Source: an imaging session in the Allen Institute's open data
# Two neurons in motor cortex trade places when an idle mouse drinks again

For more than four minutes a mouse earned no water, although a short burst from one neuron in its motor cortex would have brought a drink. Then the neuron fired and the mouse drank. Two seconds later a second cell, nearly silent for minutes, switched on. A third, which had been firing throughout the idle spell, went quiet. Over the next rewards the second cell faded, and in the next idle spell the third came back. When the mouse drank again, they traded places once more.

The neuron that earned the water has its own story. The experimenter noted a fear that it was "a lick neuron". It was indeed often active during licks at a dry port, and its bursts probably accompanied a movement, yet it was almost silent during the steady licking of drinking. Together these cells suggest that the upper layers of motor cortex may carry both an action and a slower trace of how things have lately been going.

## The system and the experiment

Excitatory neurons in layer 2/3 of motor cortex combine input from sensory cortex, frontal cortex and thalamus. They excite one another and the deeper cells that send commands out of the cortex. A brain-computer interface gives one of them a direct effect on the world. In the published version of this task, mice raise the activity of such a "conditioned neuron" within minutes, while most surrounding cells change little (Daie and colleagues, 2026, preprint).

Here the mouse was a four-month-old female whose excitatory neurons made the calcium indicator jGCaMP8s. Twenty hand-picked cells, 160 µm deep in primary motor cortex, gave usable signals during 2.5 minutes of rest and 17 minutes of task. Activity is given as the percentage rise in fluorescence above a cell's resting level. It reflects firing but does not count spikes, and it includes some light from the surrounding tissue.

Each trial began with the withdrawal of a water port, followed 0.18 s later by a tone. Whenever the conditioned neuron exceeded a threshold, the port stepped toward the mouth, about 0.2 s later. If it travelled 6 mm within 10 s, a lick released water. That neuron's signal alone accounts for the outcome of 88 of the 89 completed trials. All measurements below come from this one session, and the mouse's earlier training is not known.

## The conditioned neuron worked in runs

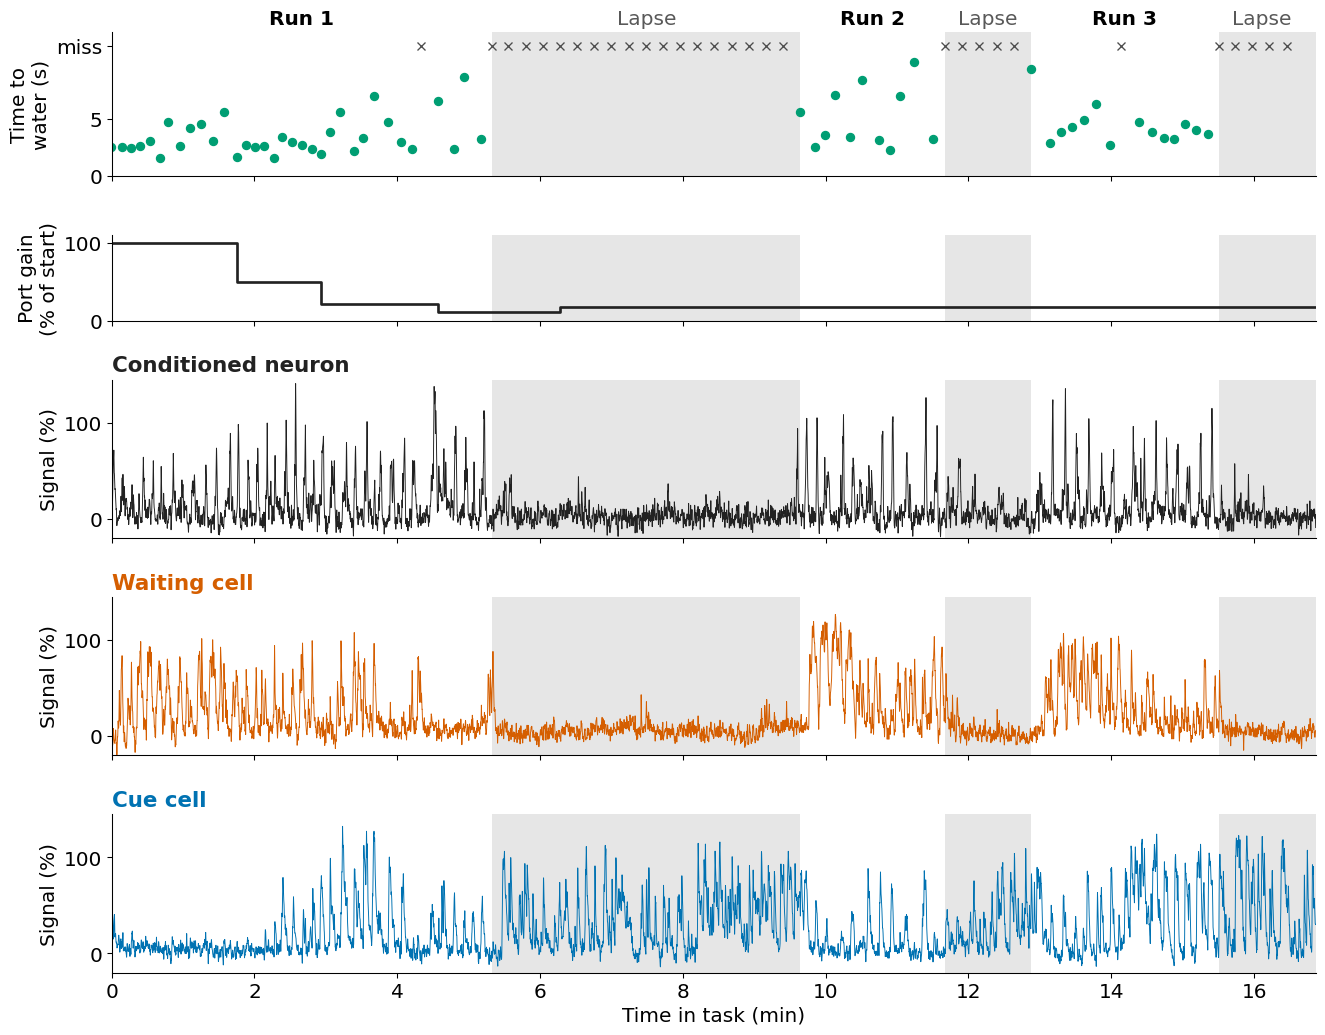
The conditioned neuron earned water on the first 30 trials, and the experimenter kept making the job harder. By trial 32 the gain, the port speed bought by a given signal, was 12% of its starting value. Four trials later the successes stopped. The session fell into three runs, with 34 of 35, 11 of 11 and 14 of 15 trials rewarded. Each ended in a lapse, of 18, 5 and 5 straight misses. Success and failure alternated only 9 times, where a random order would give about 40.

During lapses the neuron largely stopped bursting. It produced 7.0 large bursts per minute in runs and 1.3 in lapses, compared with 3.2 at rest before the task. Even at the easy starting gain, its activity would have won only about 5 of the 28 lapse trials. Nor had it worn out. Its last bursts before the three lapses peaked at 128%, 109% and 125%, all above its median of 83%.

The low gain may have provoked the first lapse. But easing the gain to 18% did not bring success for another 14 trials, and the later lapses began with no change in the rules. The likelier cause is that the mouse stopped trying and the neuron lost its input. Between trial start and the tongue's contact with the port, small shifts of the brain, a rough sign of body movement, appeared in 22% of measurements during runs and 4% during lapses. Mice in other tasks also switch between engaged and disengaged states, in step with arousal and movement (Hulsey and colleagues, 2024).

The long lapse may not have ended unaided. On its last trial the tongue touched a port that should still have been out of reach, so the experimenter may have moved it closer.

## A burst for seeking water

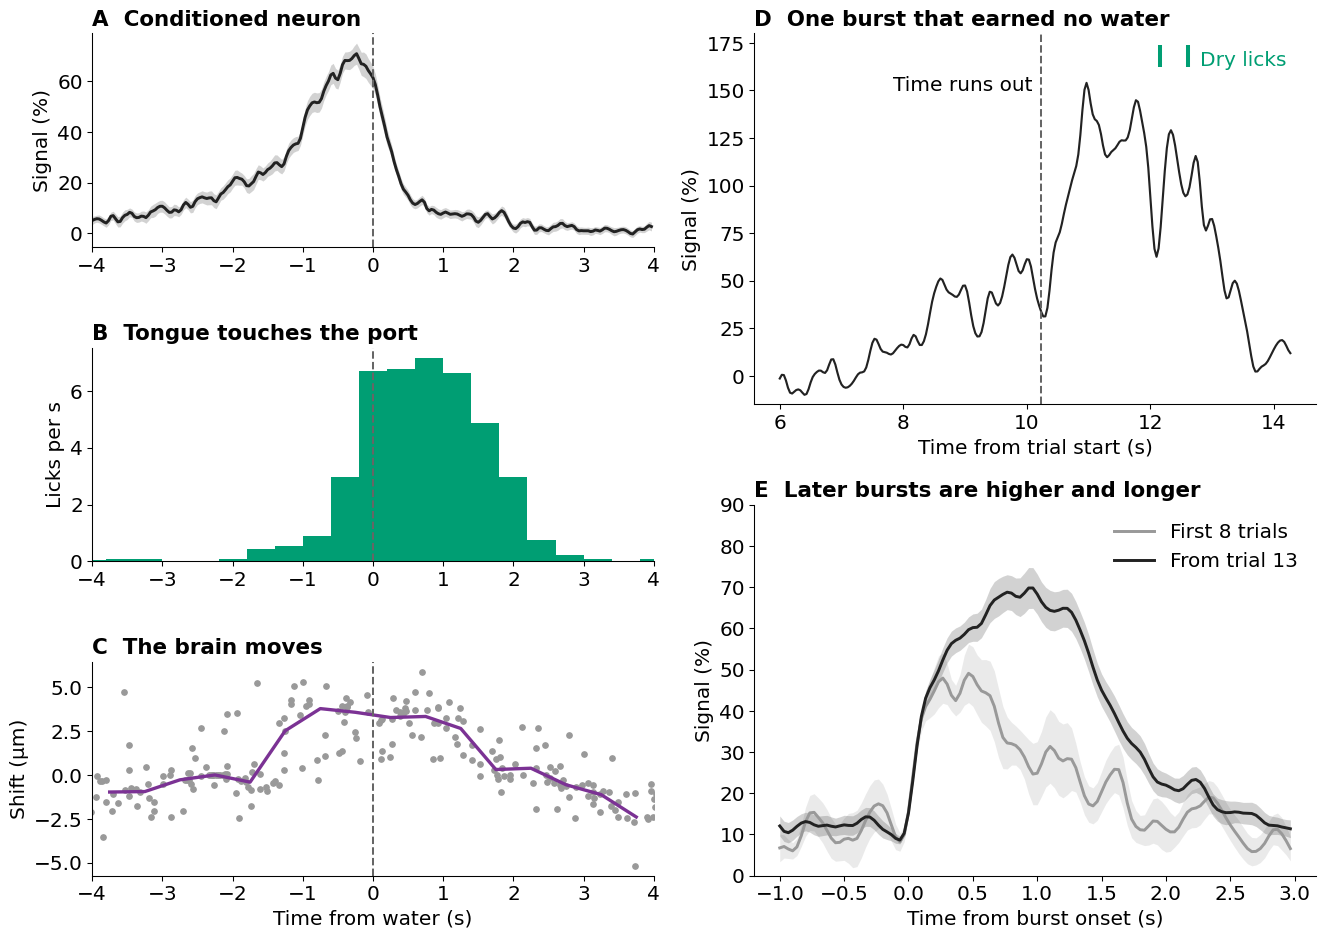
The conditioned neuron fired until water came and then stopped (panels A and B). It averaged 66% in the last 0.6 s before water and halved within about 0.3 s afterwards. A second into drinking, with the tongue striking six times a second, it averaged 7%. The rise before water is guaranteed by the task. The silence during drinking is not, and the fall occurred on all 59 rewarded trials.

Licking by itself did not silence the cell. In 13 bouts of licking at a dry port, at much the same rate, it averaged 42%. Most of these bouts followed a burst that had brought the port within reach, however, and in two of them the cell was nearly quiet.

When water failed to come, the burst occasionally ran on. On two trials the neuron fired just too late, and it spent 4.9 and 4.0 s above 30% (panel D shows the longer). Rewarded bursts spent a median of 1.8 s above that level, and never more than 2.8 s. But some fifteen other unrewarded bursts, mostly smaller, ended by themselves, typically after about a second. Water is therefore not needed to end a burst.

The burst was tied to movement. It began a median of 1.1 s before the tongue first touched the port, although the port cannot be touched until the neuron has brought it near. The brain shifted sideways by about 3 µm in the second before water (panel C). Away from any recent tongue contact, the brain was displaced in 12 of 19 measurements made while the neuron was strongly active, against 13 of 238 while it was quiet. No other cell followed the shift so closely. The shift is unlikely to have created the signal, because the same displacement continued into drinking after the signal had collapsed.

The simplest reading is that this cell takes part in reaching for the port with the tongue or jaw, and drops out once there is water to drink. Neurons in the tongue and jaw region of motor cortex are known to encode the direction of licks (Mayrhofer and colleagues, 2019). Licks into the air were not detected here, so the movement's identity is a guess. If it is right, the mouse could work the interface with an act it already knew: trying to reach the water.

The burst also grew, early and only once (panel E). Its peak averaged 63% on the first eight trials and 94% from trial 13 onward, with no further trend. Growth began after an unexplained dimming of the whole image, a minute into the task, nearly doubled the neuron's distance from threshold. It levelled off at about trial 13, when the gain was first halved. Both changes meant that water required more activity. Early water cutting early bursts short is probably not the whole explanation. Early and later bursts rose alike at first, but after half a second or so, usually before any water, the later ones were higher, at 63% against 44%.

Few other cells shared this growth. In the second before water the conditioned neuron gained 28 percentage points, while the median gain of the other nineteen cells was under 5. Three cells gained 32, 30 and 20, but the two largest gains came mostly after trial 16, when the conditioned neuron had levelled off. Time to water lengthened from a median of 2.6 s at first to 3.8 s in the last two runs, at lower gain. So sparse a change resembles the published result. But a more vigorous attempt, driving the few cells that take part in it, would explain it as well as learning aimed at one cell. Eight early trials cannot separate the two.

## A cell that fires after drinking, and then less and less

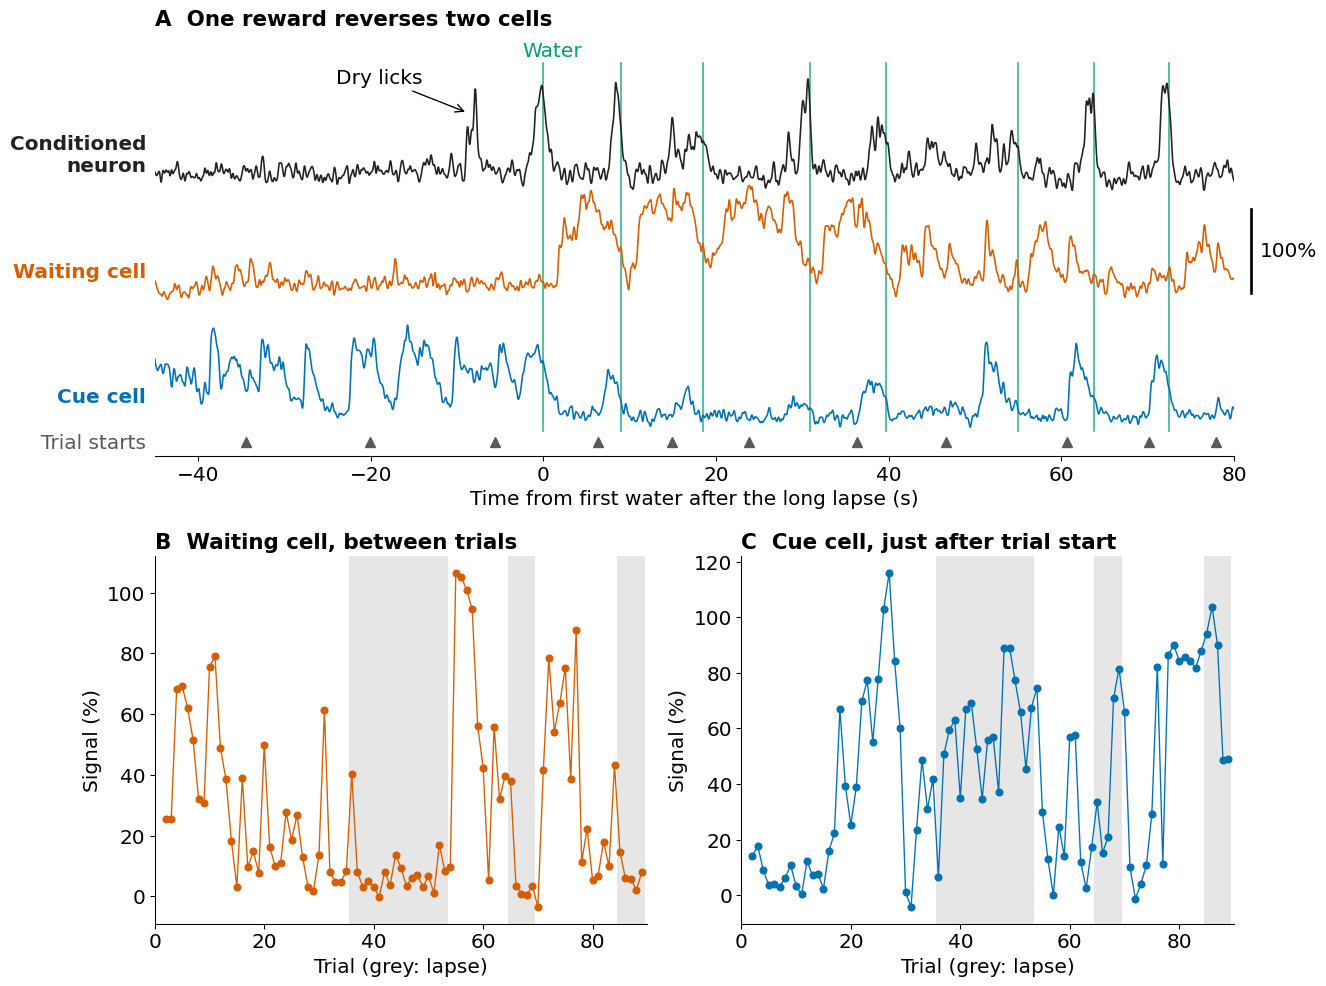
One neuron, here called the waiting cell, filled the gaps between rewards. It was quiet during drinking, at 7%, and rose as licking ended, averaging 39% from three to five seconds after water. It gave a further sharp response when the next trial began, then sank as the conditioned neuron took over. During lapses it averaged 6%.

It switched on with the first drink after a lapse (panel A). In the half minute before the reward that ended the long lapse it averaged 11%, and in the half minute after, which brought two more rewards, 80%. At the end of the second lapse it went from 1% to 48%. It came on 1.8 and 2.4 s after the first water, and averaged 76% and 42% even before the second. A bout of apparently dry licks just before the first of these rewards, complete with a burst in the conditioned neuron, left it at 10%. Licking alone was therefore not enough on that occasion. Nor did the cell need the port close to the face: on one trial it held near 97% for four seconds with the port fully withdrawn.

The waiting cell then faded over tens of seconds to minutes, and was stronger again when the next run began (panel B). From the first five rewards of a run to the last five, its activity after drinking fell from 50% to 25% in the first run, from 88% to 38% in the second and from 58% to 20% in the third. The decline was ragged, but slow fluctuations unrelated to the runs would match it only about once in a hundred tries, even allowing for a search through twenty cells. Its level just after the next trial began fell too, from between 73% and 86% to between 28% and 59%.

Bleaching and a steadily filling stomach would not reverse after a pause, although a short-lived quenching of thirst might. The gain was constant in the last two runs. The cell's activity did vary with small changes in the brain's position, but allowing for position, or for the number of licks, left the decline almost unchanged.

Because it had faded before all three lapses, it is tempting to call this cell a gauge of motivation, but it is a poor one from trial to trial. Its level before a successful trial said little about how quickly water would be earned, with a correlation near zero. It was nearly silent while the mouse won trials 32 to 34 at the hardest gain. Yet on the first trial of each lapse it still reached 49% to 65% after the start, close to its usual 53% during runs. Lasting silence came only after the rewards stopped.

The cell behaves more like an after-effect of drinking that is strongest when water has been scarce, although it also fired now and then at rest, with no water at all. One possible source is a reward-driven input, perhaps from frontal cortex or a neuromodulatory system, that weakens as reward becomes routine. Another is an unmeasured movement or posture that the mouse adopts after its first few drinks and then abandons.

## A cell that keeps firing when the mouse is idle

A second neuron, the cue cell, showed that the start of a trial still reached motor cortex during lapses. It rose by 33 percentage points at trial start in lapses and by 28 in runs. After a full withdrawal of the port it reached half its peak in about 0.15 s, before the tone had sounded. It also responded, about 0.1 s later, on six of ten trials when the port had no distance to withdraw, so either event seems able to trigger it. Overall it was more active in lapses than in runs, at 35% against 21%. Whatever failed during a lapse, the mouse had not simply stopped registering the trials.

This cell went quiet when rewards resumed (panels A and C). Across the same two half-minute comparisons in which the waiting cell switched on, the cue cell dropped from 52% to 10% and from 43% to 12%. The opening of the task looked similar: it averaged 24% at rest and 5% over trials 2 to 16. Then it escaped. Its level just after trial start rose from 8% on those trials to 68% on trials 18 to 29. In the later runs it returned after about six rewards, lastingly in the third run but only briefly in the second.

Fresh reward is not the whole story. Near the end of the first run, with no pause beforehand, the cell fell almost as sharply, from 39% in one half minute to 7% in the next. And over the last seven rewarded trials of the session it was about as active as in any lapse.

Across trials the two cells were opposed, with a correlation of −0.42. They are unlikely to be simple mutual rivals, since both rose at trial start, both were quiet during drinking, and at rest they were weakly positively correlated. One guess is that a single slow influence excites the waiting cell and suppresses the cue cell, the latter perhaps through local inhibitory neurons. There is precedent for cells that favour an absence of reward: some neurons in monkey motor and premotor cortex fire more after unrewarded trials (Ramkumar and colleagues, 2016). The cue cell differs in that its quiet and busy spells spanned many trials, and some busy spells came amid steady reward.

## The same start, a changing set of cells

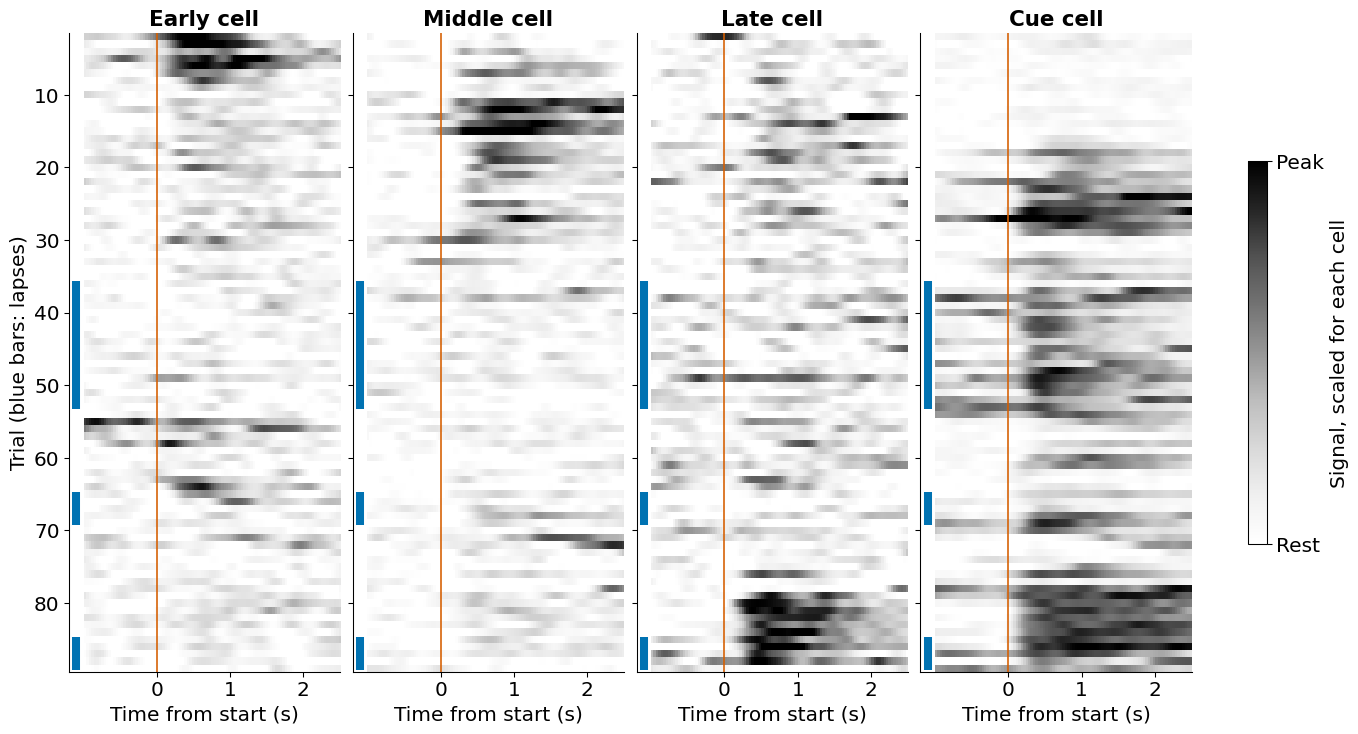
Nine of the twenty cells responded clearly to the start of a trial, but they did not all respond in the same minutes. In six of them, the stage of the session explained 36% to 62% of the trial-to-trial variation in that response. This held among rewarded trials that followed a reward, so it does not simply restate the lapses.

An early cell rose by 32 percentage points on trials 2 to 9 and by 6 thereafter. A middle cell peaked at 34 points on trials 10 to 17 and gave 7 in the last two runs. A late cell gave 6 points for most of the session, then 36 on the last six rewarded trials. Its step up came within a few trials of the cue cell's final return. An unidentified signal first appeared in the rig's log on that same trial, so an outside disturbance is possible.

From the nine responses alone, a held-out trial could be placed in the right one of seven stretches of the session 48% of the time, against 15% by chance. Arbitrarily placed stretches did nearly as well, at 40%, so this points to slow drift rather than seven distinct states.

Timing was more stable. For these nine cells, the average time course around trial start and water had a median correlation of 0.91 between the first run and the later two. Much of that shape was common to all nine, since different cells correlated at 0.73. The conditioned neuron matched itself at 0.96. Cells mostly kept their place in the trial while their strength changed severalfold.

Loss of focus is an unlikely general cause. The average imaging depth varied by only about 1 µm across these stretches. The late cell was visibly active at rest before the task, and it gave brief responses to water during the first run. The early cell is less secure, because its decline coincided with the dimming of the image, although it revived briefly in the second run. Changes this quick and reversible look more like shifts in shared input or excitability than like rewiring. Small changes in how the mouse reacted to the departing port and the tone could also produce them.

## What the circuit appears to do

On the scale of seconds, these cells divide a trial into parts. One group answers the start, the conditioned neuron and a few partners fire during the attempt, and the waiting cell bridges the gap to the next trial. In between, most signals dip during drinking, though movement or blood flow may explain the smaller dips. On the scale of minutes, something changes how strongly each cell takes part. For two cells, the balance flipped with the first water after a pause.

That reversal rests on two restarts and the opening of the session, in two cells singled out after the fact. Without measurements of pupil, tongue and paws, a memory of reward cannot be told apart from the arousal and posture that reward brings. The two readings could be separated by giving free water during a lapse while tracking the body. If the waiting cell and the cue cell reversed without any lasting change in movement or arousal, they would probably be carrying the recent history of reward itself.

